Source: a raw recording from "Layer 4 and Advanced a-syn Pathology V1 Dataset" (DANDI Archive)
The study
Alpha-synuclein preformed fibrils, which seed Lewy-like aggregates, were injected into mouse primary visual cortex (V1), and neuronal calcium was imaged there in vivo: in layer 4 at 3-6 months, and in Thy1-jRGECO1a mice at an advanced stage (about 11-13 months).

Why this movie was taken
It is one of many recordings collected to follow V1 activity, not chosen for what it shows. Live Thy1-jRGECO1a mouse 1225, 11 months after injection; the file does not say whether it got fibrils or was a control. The run is labelled DG, read as drifting gratings; stimulus times are not stored. Two-photon imaging of jRGECO1a, a red calcium indicator in excitatory neurons that brightens when they fire; it does not label aggregates. Left: fluorescence, fixed contrast. Right: same field, dF/F above each pixel's 30th percentile in this clip, 0% (black) to +58% (white); fine speckle is noise, embossed edges are tissue motion. Excerpt of raw frames 557-1156 of 1500 (10 Hz), 4 averaged per frame: 150 frames, 0.4 s apart, 0-59.6 s. Rigidly aligned and smoothed in time and space, so brief or small events are blurred; bleaching is not corrected. Scale not recorded; the picture may be rotated or mirrored.

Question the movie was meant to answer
During the visual stimulation run, does fluorescence change in this field, and if so where, when and how strongly?

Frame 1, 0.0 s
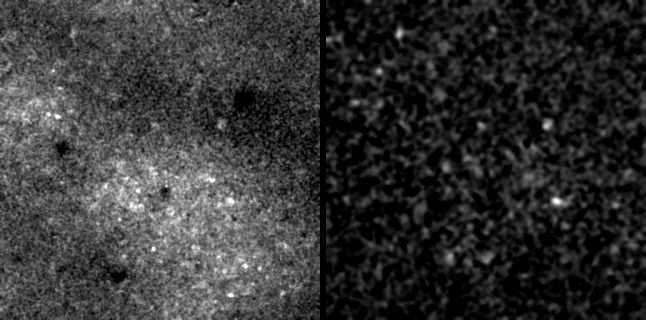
Excitatory neurons of mouse primary visual cortex fill this field, and Thy1-driven jRGECO1a reports their calcium. When a neuron spikes, voltage-gated channels admit calcium, which binds the indicator and brightens it quickly; the signal fades as calcium is pumped out, with a half-decay of only 0.11-0.18 s in V1 of anaesthetised Thy1-jRGECO1a mice [PMC6181368]. In healthy V1, many of these cells prefer one orientation or direction of a drifting grating, so a stimulus normally recruits a scattered subset while local axons and dendrites add a more diffuse signal. Alpha-synuclein aggregates could disturb this by altering synapses or excitability, but this animal's treatment is unknown and the indicator does not show aggregates.

No strong shared response is visible at this moment. Fine-grained neuropil dominates, with few distinct cell bodies, and the dark round gaps are probably blood vessels, which lack indicator. Fixed bright specks are probably jRGECO1a trapped in lysosomes, known from this indicator and these mice [PMC4846379, PMC6181368], or, in an old brain, lipofuscin. Only a few small, isolated spots stand above their own baseline, including a roundish one beside the largest gap and another in the brighter neuropil below it. These may be active somata or dendrites, though a single frame cannot separate them from noise. Whether a grating is on is unknown.

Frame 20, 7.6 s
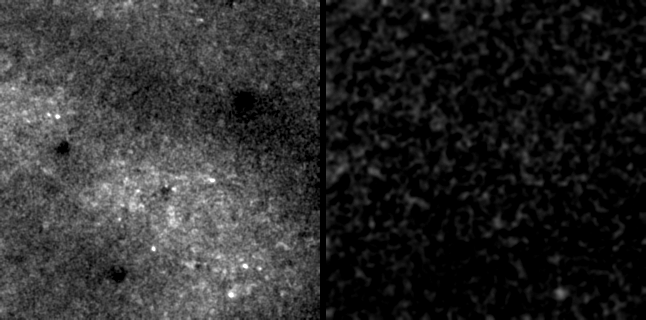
The network passed through a brief, shared rise in activity and is quiet again. From a low point at about 2.8 s the neuropil brightened diffusely to roughly 10% above baseline at 4.4 to 4.8 s and was back down by 6.4 s. This probably reflects synchronous calcium entry into many axons and dendrites, driven by a grating, a change in arousal or a spontaneous cortical event; a small axial shift of the tissue could contribute.

Around it, different neuronal elements fired at different moments. A compact spot beside the left-hand vessel brightened at about 3 s, while the neuropil was still at its low, peaked at 3.6 to 4.0 s and had largely faded by 5.2 s. One right of the central vessel joined at the height of the rise, and two neighbours in the lower bright neuropil flared together only at 5.2 to 6.0 s, as the shared signal fell. One of that pair left a faint remnant at 6.4 s and none now, so its spiking had probably stopped. They may be small somata or dendrites cut in cross-section.

The two spots singled out at 0.0 s had faded by 1.2 s, so they were more likely brief transients than fixed specks.

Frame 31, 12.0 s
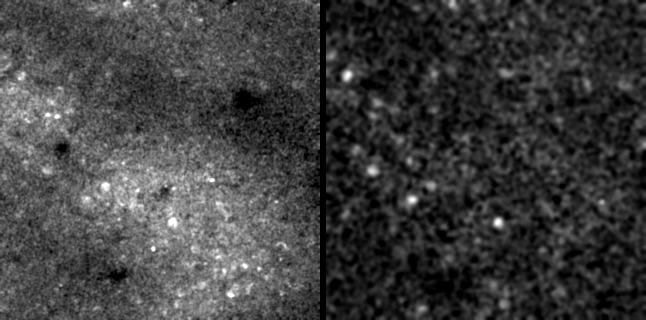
The network has moved from quiet into another bout of activity, in which a scattered subset of excitatory neurons fires over a modest rise in the surrounding neuropil, about 8% above baseline and no stronger than the first. Apart from a weak shared rise at about 8 to 9 s, little happens until 9.6 s. At 10.4 s, against a still dark neuropil, a few compact elements light up, and two in the upper and middle field are gone by 11.2 s. One in the central bright neuropil instead climbs to near the top of the dF/F scale at 11.2 s, then drops to a weak remnant at 12.0 s as a close neighbour flares.

Another neuron above the left vessel stays strong from 11.2 to 12.0 s, while one in the central neuropil builds up, as does the neuron beside the left vessel that fired at 3 to 5 s. Sparse, staggered recruitment fits differently tuned cells answering a grating, but spontaneous or arousal-linked firing could look similar. These round profiles are probably somata.

The bright speck in the lower neuropil brightened at 7.6 s and again at 10.4 to 11.2 s, so it belongs to an active cell and is not only inert lysosomal indicator or pigment.

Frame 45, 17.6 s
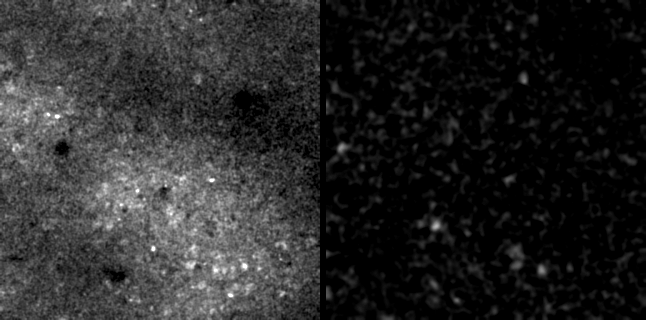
The network ends its second bout, fires again with a partly new set of neurons, then falls quiet. The cells active at 12.0 s have largely faded by 12.8 s. At 14.4 s the neuropil rises again, staying about 10% above baseline until 16.0 s, and two of them, the one beside the left vessel and the central one, refire, the central one near the top of the scale. Such repeats suggest stable neurons responding to recurring input, perhaps a grating, though shared spontaneous drive would also fit.

By 15.6 to 16.4 s recruitment has shifted to a different group: several neurons in the dimmer upper tissue, a pair in the lower neuropil and one left of the lower vessel. Some upper cells are still bright at 16.8 s, and one leaves a trace at 17.6 s, probably from continued spiking, since jRGECO1a itself decays within a fraction of a second.

The neuropil falls sharply by 16.8 s and is still falling at 17.6 s. Reduced synaptic drive is plausible, but slight axial movement or blood-volume changes could also dim the field. Even so, one cell in the left-central neuropil strengthens into 17.6 s.

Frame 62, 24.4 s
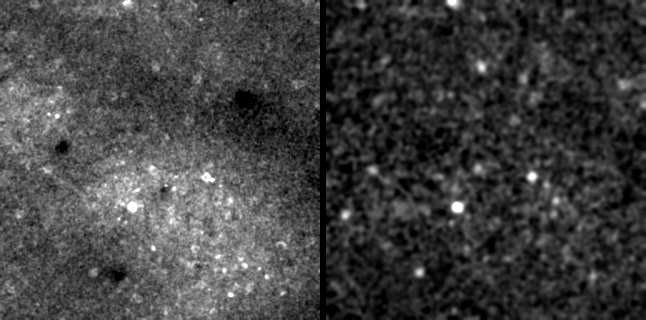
The network leaves its quiet state through two more bouts, the second the stronger. At 18.0 to 18.4 s the neuropil is at its lowest so far, about 7% below baseline, yet an elongated, two-part element in the dim central tissue is already active at 18.4 s; it also fired at 16 s. It persists to 20.8 s, when a beaded row beside it brightens; these are probably dendritic segments carrying calcium, though separate small profiles could line up by chance. Two upper neurons and one in the left-central neuropil start firing at 18.8 to 19.2 s, while the neuropil is still below baseline and only beginning its slow climb to a peak near 21 s, so local firing can precede the shared signal.

By 22.0 s most activity has cleared, apart from a central neuron that fires to 22.8 s. A lower-neuropil neuron flares alone at 23.6 s. The left-central neuron refires from 23.6 s and reaches the top of the dF/F scale by 24.0 s, probably from a longer or faster spike burst, just before the neuropil rises at 24.4 s. Others join beside the lower vessel, right of the central vessel and in the upper tissue. Recurrent but variable recruitment fits changing gratings or arousal; spontaneous input is equally possible.

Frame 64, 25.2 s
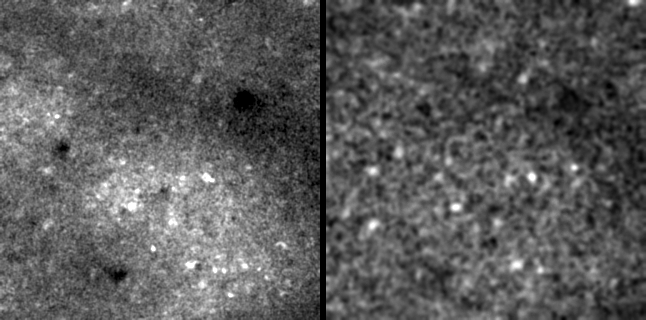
The bout begun at 24.0 s spreads from a few strongly firing neurons into the wider network. The neuropil brightens through 24.8 s and by 25.2 s is nearly 20% above baseline over most of the field, so 24.4 s caught only the start of its rise. Many axons and dendrites are probably taking up calcium together, driven by a grating, arousal or spontaneous input. A slight focus shift could contribute, and the vessels cannot exclude a general brightness change, because dF/F is damped in dark pixels.

Individual neurons are turning over meanwhile. The left-central neuron peaks at 24.0 to 24.4 s and then declines gradually, still clearly bright at 25.2 s although the neuropil around it has risen. The cell beside the lower vessel and the upper neuron fade. The neuron right of the central vessel stays strong, the one beside the left vessel peaks at 24.8 s, and others appear in the lower neuropil and left tissue by 25.2 s. Several strong cells thus peak ahead of the diffuse signal.

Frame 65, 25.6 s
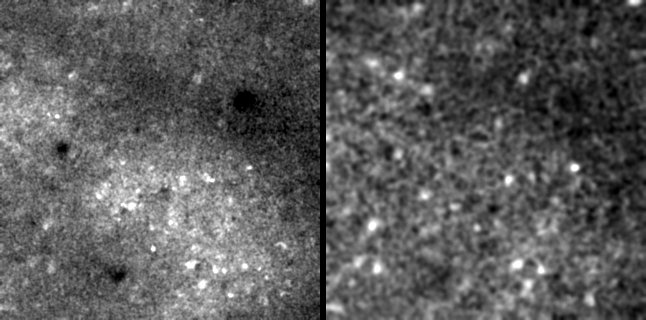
The bout passes to a partly new set of neurons while the shared neuropil signal shifts across the tissue. The neuron right of the central vessel, near the top of the dF/F scale at 25.2 s, is now only a weak remnant, as expected if its burst stopped and calcium was cleared. Its neighbour nearer that vessel brightens over the same 0.4 s, and another to its right strengthens further. Opposite changes in such close neighbours argue for separate firing rather than a common brightness shift.

The left-central neuron is now weak and the one beside the left vessel is nearly back to baseline. Several cells in the upper-left tissue and one left of the lower vessel light up, and the lower-neuropil group grows. This turnover could reflect different tuning or spike timing within one shared drive.

The neuropil around the upper-right vessel already dims, from about 16% to 12% above baseline, while the lower-left tissue still climbs, from about 24% to 28%. Synaptic drive is probably waning in one region while it peaks in another, although slight tissue tilt or a blood-volume change could look similar.

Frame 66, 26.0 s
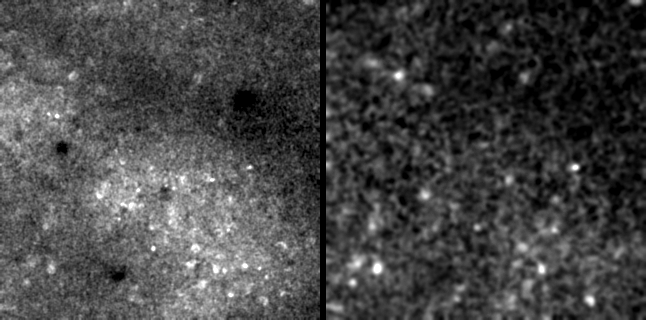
The shared drive collapses and leaves a handful of neurons still active. Neuropil dF/F falls across almost the whole field within 0.4 s, including the left tissue that was still raised at 25.6 s, so the dimming that began around the upper-right vessel was the leading edge of a general decline. Many axons and dendrites have probably stopped taking up calcium and are clearing what remains; the lower neuropil lags, keeping a clear excess.

The cells separate by how long they stay bright. The neuron beside the left vessel and the strongest of the lower-neuropil group are nearly back to baseline, and the one right of the central vessel is fading. One upper-left neuron, another at the left edge of the central neuropil and one left of the lower vessel hold their signal, while a cell near the bottom right strengthens. Their persistence argues against a large focus shift. Because jRGECO1a signals halve in well under 0.4 s in V1 of anaesthetised Thy1-jRGECO1a mice [PMC6181368], the steady ones are probably still spiking beyond the common input, apart from some blurring by the temporal smoothing.

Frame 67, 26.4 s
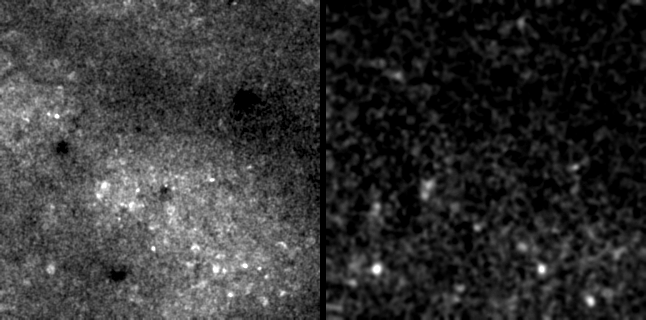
The network settles further toward quiet, with the neuropil falling almost to baseline across the upper tissue and leaving an excess of about 9% in the lower neuropil. This continues the decline seen at 26.0 s and probably reflects calcium clearance after the shared drive ended, though a small focus change could add to it.

The neurons that outlasted that drive now separate. The upper-left neuron drops to a faint remnant, as does the small bright element below the upper-right vessel, suggesting their spiking has stopped. The neuron left of the lower vessel stays near the top of the dF/F scale, and one lower-neuropil cell and the one near the bottom right also persist. Since others lost much of their signal in 0.4 s, as expected for this fast indicator, these are probably still spiking; a larger calcium load alone would not easily hold the signal this long.

At the left edge of the central neuropil, the active cell weakens while an immediate neighbour brightens, so local recruitment continues despite the fading shared signal.

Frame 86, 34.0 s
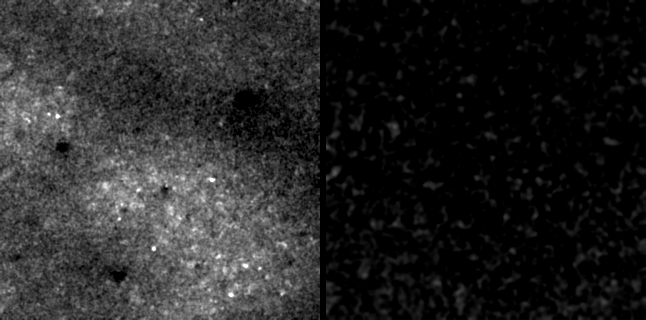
The network finishes its large bout, fires through two weaker rises separated by a deep lull, and is quiet again at 34.0 s. By 27.6 s the neuropil has fallen further and the neuron left of the lower vessel is only a remnant, so its persistence was temporary. At the left edge of the central neuropil, the neighbour recruited at 26.4 s outlasts the first cell. Another neuron, above the left vessel, fires strongly and stays bright to 28.8 s as the neuropil rises modestly.

At 30.4 s almost all activity is gone. The fixed specks and vessels remain visible, so a large focus shift is unlikely, though a small one could contribute. The neuropil rises again by 31.6 s, when a neuron just below the left vessel fires strongly. By 32.8 s that signal has nearly cleared and others are active, including one right of the lower vessel. Changing participants under weak shared drive fit either changing gratings or spontaneous cortical fluctuations.

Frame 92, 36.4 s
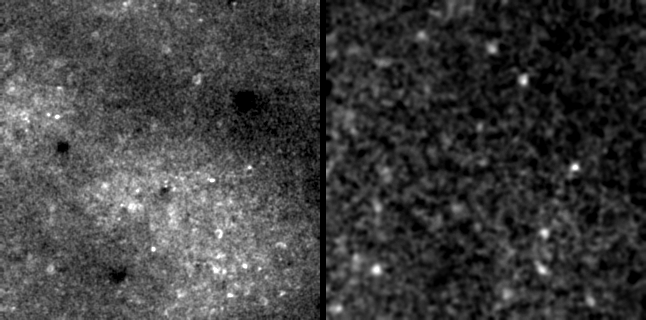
The network stays quiet for about a second, then enters another shared bout, led again by isolated neurons. With the neuropil still near baseline, a neuron just below the left vessel brightens briefly at 34.8 s, and one between the central and lower vessels fires at 35.6 s. The latter holds to 36.0 s, then clears just as the neuropil rises broadly, so its timing differs from the common signal.

By 36.4 s the neuropil is higher still. Neurons left of the lower vessel and in the upper tissue, both weak at 36.0 s, have strengthened sharply, while a small element below the upper-right vessel and two lower-neuropil cells appear. Many of these are returning: the upper cells, the lower pair and the one left of the lower vessel also fired together at about 16 s, so a loose assembly is being recruited again, as a repeated input or brain state would do. Two of the active profiles are now ring-shaped, supporting somata with indicator in the cytoplasm and little in the nucleus.

Converging synaptic input, from a grating or spontaneous activity, is plausible. The tissue also shifts slightly in the plane here, so accompanying axial movement may contribute to both the rise and the newly visible rings.

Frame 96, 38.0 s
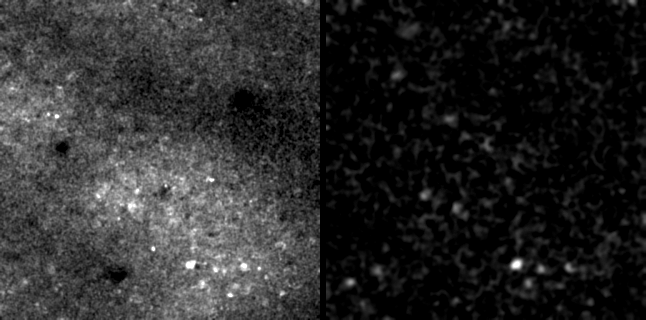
The network holds its shared drive for about another second while swapping participants, then falls abruptly quiet. The neuropil stays raised through 37.2 s, slips by 37.6 s and drops across the field by 38.0 s, probably as synaptic input ends and axons and dendrites clear calcium.

The swap comes between 36.8 and 37.2 s. The two upper neurons and the small element below the upper-right vessel vanish, and the cell left of the lower vessel fades. Over the same step, a lower-neuropil neuron, only faint at 36.8 s, jumps to the top of the dF/F scale, and cells in the upper-left and central tissue appear. Many of the bout's cells, including the one left of the lower vessel, the upper-left neuron and the lower-neuropil group, also fired together at about 25.6 to 26.4 s, so this is partly a repeat of an earlier pattern. A change in visual input could time the handover, although a small axial shift could also swap the visible profiles.

The lower-neuropil neuron stays bright at 38.0 s while its two neighbours to the right fade, so it is probably still spiking. One cell at the left edge of the central neuropil also persists despite the collapse.

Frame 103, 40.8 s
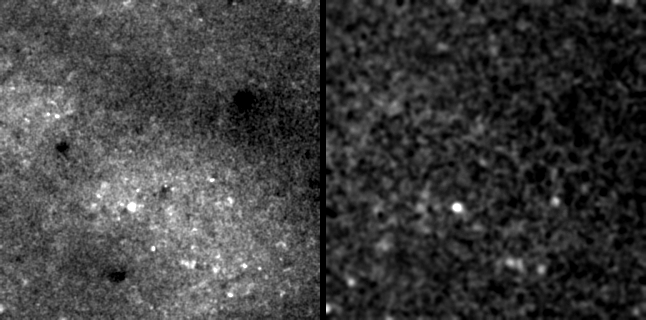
The network drops into one of its deepest lulls, then enters a new shared bout within about two seconds. The lower-neuropil neuron that was bright at 38.0 s is only a remnant by 38.4 s and gone by 38.8 s, which fits a burst that had ended and calcium being cleared. Neuropil dF/F is then almost absent across the field, yet one small element in the dim tissue above the upper-right vessel brightens alone and lasts to 39.2 s. It may be a dendrite or bouton firing without shared drive, though a small axial shift could also expose it.

By 40.0 s the neuropil is recovering, and it keeps rising through 40.8 s, more in the left tissue than around the upper-right vessel. A neuron left of the central vessel, probably the one that peaked at 24.4 s, jumps from weak to the top of the scale by 40.4 s and holds, suggesting sustained spiking. Its left neighbour fades, while a neuron to the right and a lower-neuropil group strengthen. Here the strong firing accompanies the shared rise, so local firing does not always lead it.

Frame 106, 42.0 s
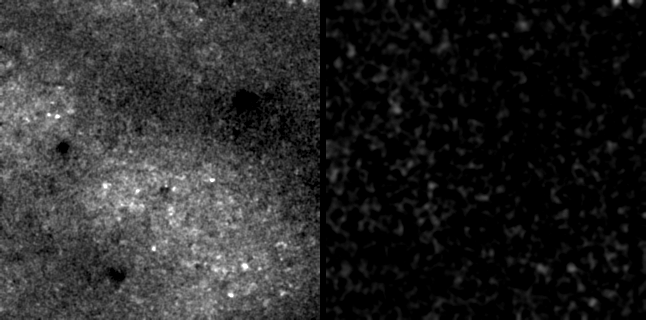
The network carries its shared bout to a peak and then drops abruptly into a deep lull. Neuropil rises a little further across the field at 41.2 s, yet the left-central neuron has already fallen from the top of the dF/F scale to a moderate signal, and it is gone by 41.6 s. Its burst therefore probably ended while common input was still strong, leaving calcium to be cleared.

Meanwhile, the neuron above the left vessel brightens at 41.2 s, holds to 41.6 s and leaves only a trace at 42.0 s. The neuron to the right and the lower-neuropil group fade more gradually.

Neuropil slips at 41.6 s, then falls almost everywhere by 42.0 s, most completely in the right tissue. Synaptic drive has probably stopped, but so steep and widespread a drop may include slight axial movement or a blood-volume change. Vessels and several fixed specks stay in place, arguing against a large shift.

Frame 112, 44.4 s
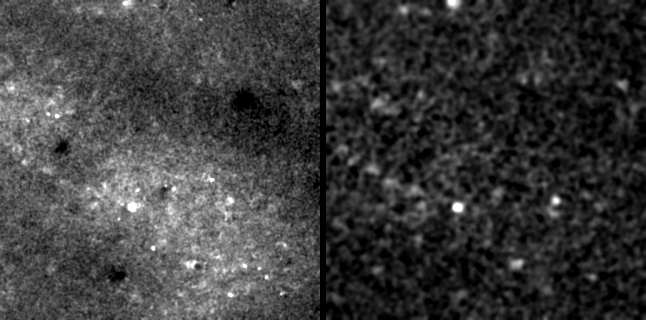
The network sinks to a near-complete lull, then re-enters a shared bout. Neuropil dF/F almost vanishes at 42.4 to 42.8 s, about 8% below its usual baseline, consistent with calcium clearance after synaptic drive ended. It returns faintly at 43.2 s and rises through 44.0 s, first more in the left tissue and then across the field, suggesting common input recruiting many axons and dendrites over about a second. A grating or spontaneous drive would fit.

The left-central neuron, below and left of the central vessel, is the same cell that peaked at about 24 and 40.4 s. It is weak at 43.6 s, reaches the top of the dF/F scale by 44.0 s and holds, probably spiking repeatedly. It strengthens with the shared rise rather than ahead of it, and its return on successive bouts suggests an input that suits it. Another at the upper edge is also strong by 44.0 s, while one right of the central vessel sharpens at 44.4 s.

By 44.4 s a loose row of spots runs from below the left vessel toward the central neuropil, perhaps a calcium-filled dendrite or axon. The left vessel's outline and several fixed specks have changed, however, so slight axial movement may have exposed it and added to the rise.

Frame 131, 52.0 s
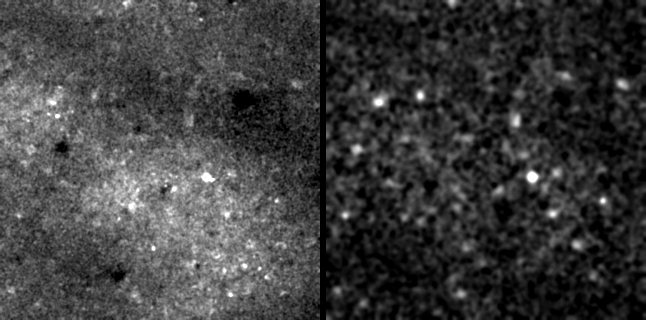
The network passes through two more shared bouts, around 48.0 and 52.0 s, separated only by a return to about baseline. The neuron below and left of the central vessel clears by 45.6 s, fires again to the top of the dF/F scale at 46.8 s, is still strong at 48.0 s and has cleared by 49.6 s. It therefore fires in separate bursts, as repeated gratings or recurring spontaneous drive could produce. At 48.4 s the upper neurons, the lower pair and the cell left of the lower vessel fire together, the group that was co-active at about 16 and 36.4 s, so the same loose assembly has returned.

At 49.6 s neuropil is back near its baseline, yet a neuron just right of the central vessel and three lower-neuropil cells are active, so local firing again outlives shared input. The first is gone by 50.8 s, when a neighbour farther from the vessel, also active at 46.8 s, refires and stays near the top of the scale to 52.0 s. Its ring-like profile at 50.8 s supports a soma. Two cells beside it brighten too, but only one persists, so they are probably separate elements.

By 52.0 s the neuropil has risen broadly and two upper-left neurons have joined.

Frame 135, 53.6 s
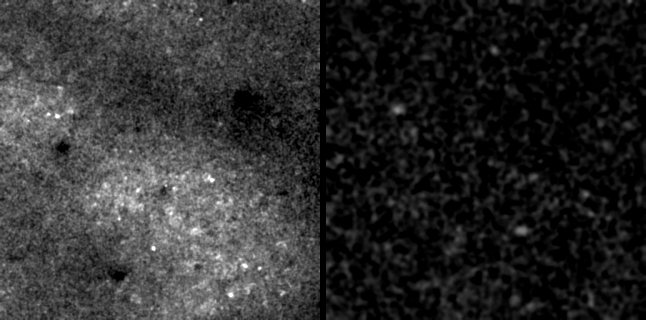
The network ends its shared bout and returns to baseline, with the decline sweeping unevenly across the tissue. Neuropil is still high at 52.4 s, when a lower-neuropil neuron, moderately active since 51 s, peaks near the top of the dF/F scale and another just right of the left vessel is strong. By 52.8 s the right and lower tissue has dimmed, while the upper-left and left neuropil holds until about 53.2 s; by 53.6 s almost all of the excess has cleared. Synaptic drive probably wanes region by region, although tissue tilt or blood-volume change could mimic this.

The strong neuron right of the central vessel fades progressively from 52.4 s to a faint trace by 53.2 s, as expected when spiking stops and calcium is cleared. The other two hold to 52.8 s but are also gone by 53.2 s.

Two weak elements, one between the upper-left neurons and one in the lower central neuropil, appear at 53.2 s and persist, so they may be firing without shared drive. A slight axial shift exposing them remains possible.

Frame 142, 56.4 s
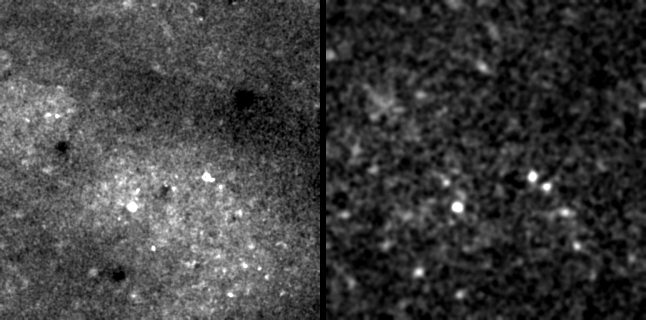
The network clears its last activity, passes through a moderate lull at 54.4 to 54.8 s, about 4-5% below baseline, then builds a new shared bout over about two seconds. The two weak elements left at 53.6 s have gone by 54.4 s, so they did not represent lasting activity. A lower-neuropil neuron fires first, at 55.2 s, while the surrounding neuropil is barely rising. By 55.6 s a close neighbour joins it, as does the neuron beside the lower vessel that fired at 24.4 s; the first two then fade while that cell persists. The cell farther left of that vessel, part of the 25.6, 36.4 and 48.4 s group, stays silent.

The neuron below and left of the central vessel, the one active at 44.4 and 46.8 s, surges at 56.0 s and reaches the top of the dF/F scale by 56.4 s, with a pair right of that vessel strengthening alongside. A faint branched patch above the left vessel may be dendrites filling with calcium, or slight motion.

Shared rises have recurred roughly every 4 s since 36.4 s. Such regularity favours paced input such as gratings, though a slow intrinsic rhythm remains possible.

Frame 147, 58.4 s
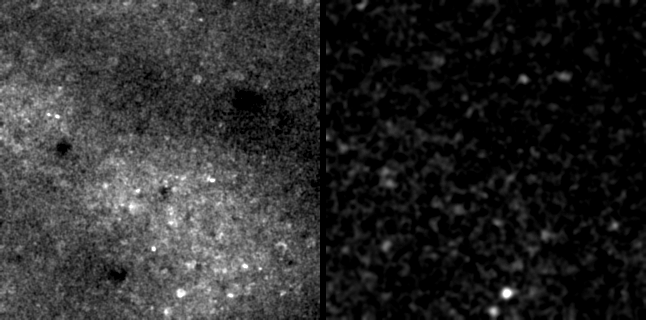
The network sustains its shared bout for just over a second, hands activity to a new set of neurons, then falls quiet. Neuropil stays raised from 56.8 to 57.6 s, slips at 58.0 s and is back near baseline and still falling at 58.4 s, probably as synaptic drive ends and axons and dendrites clear calcium. The tissue around the upper-right vessel dims first and the lower tissue last, as in the bouts that ended near 26 and 53 s, so the drive probably wanes region by region.

The neuron below and left of the central vessel and the pair right of it weaken between 56.8 and 57.2 s, while neuropil is still high, so their bursts probably end before the common input does. A neuron nearer that vessel and a lower-neuropil cell then take over; the same neuron also fired late in the bouts at about 5, 25.6 and 49.6 s. At 58.0 s a neuron near the lower edge reaches the top of the dF/F scale and holds through the collapse, suggesting firing late in the bout or beyond it.

The upper-right vessel's dark profile broadens by 58.4 s and ring-shaped somata come into view nearby, so axial movement or dilation may deepen the drop.

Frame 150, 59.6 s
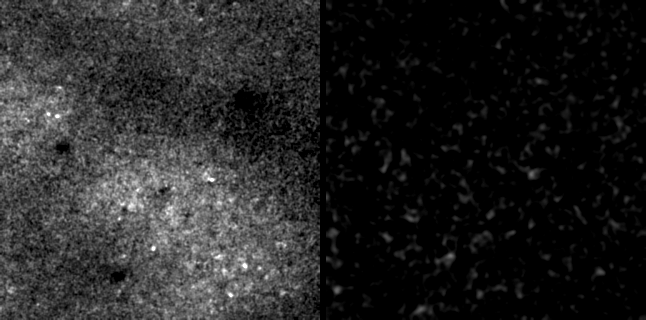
The network finishes clearing its last bout and stays silent to the end of the clip. The little neuropil signal left at 58.4 s is gone by 58.8 s, and no shared rise follows. The neuron near the lower edge falls from the top of the dF/F scale to moderate at 58.8 s and is gone by 59.2 s, along with its weaker neighbour, so its burst had probably ended by about 58.4 s and calcium was being cleared.

A small element above the upper-right vessel outlasts them, fading only by 59.6 s. Faint signal right of the central vessel lies beside a fixed bright speck, so slight motion could explain it. The scattered flecks at 59.6 s look like noise, since the smoothing has fewer frames to average there.

The lull bottoms at 58.8 to 59.6 s, some 4 to 5 s after the one at 54.4 to 54.8 s, so single intervals vary around the roughly 4 s pace. That pace is what a repeating stimulus would impose, with the network's own fluctuations adding jitter; without stimulus times this movie alone cannot prove it.

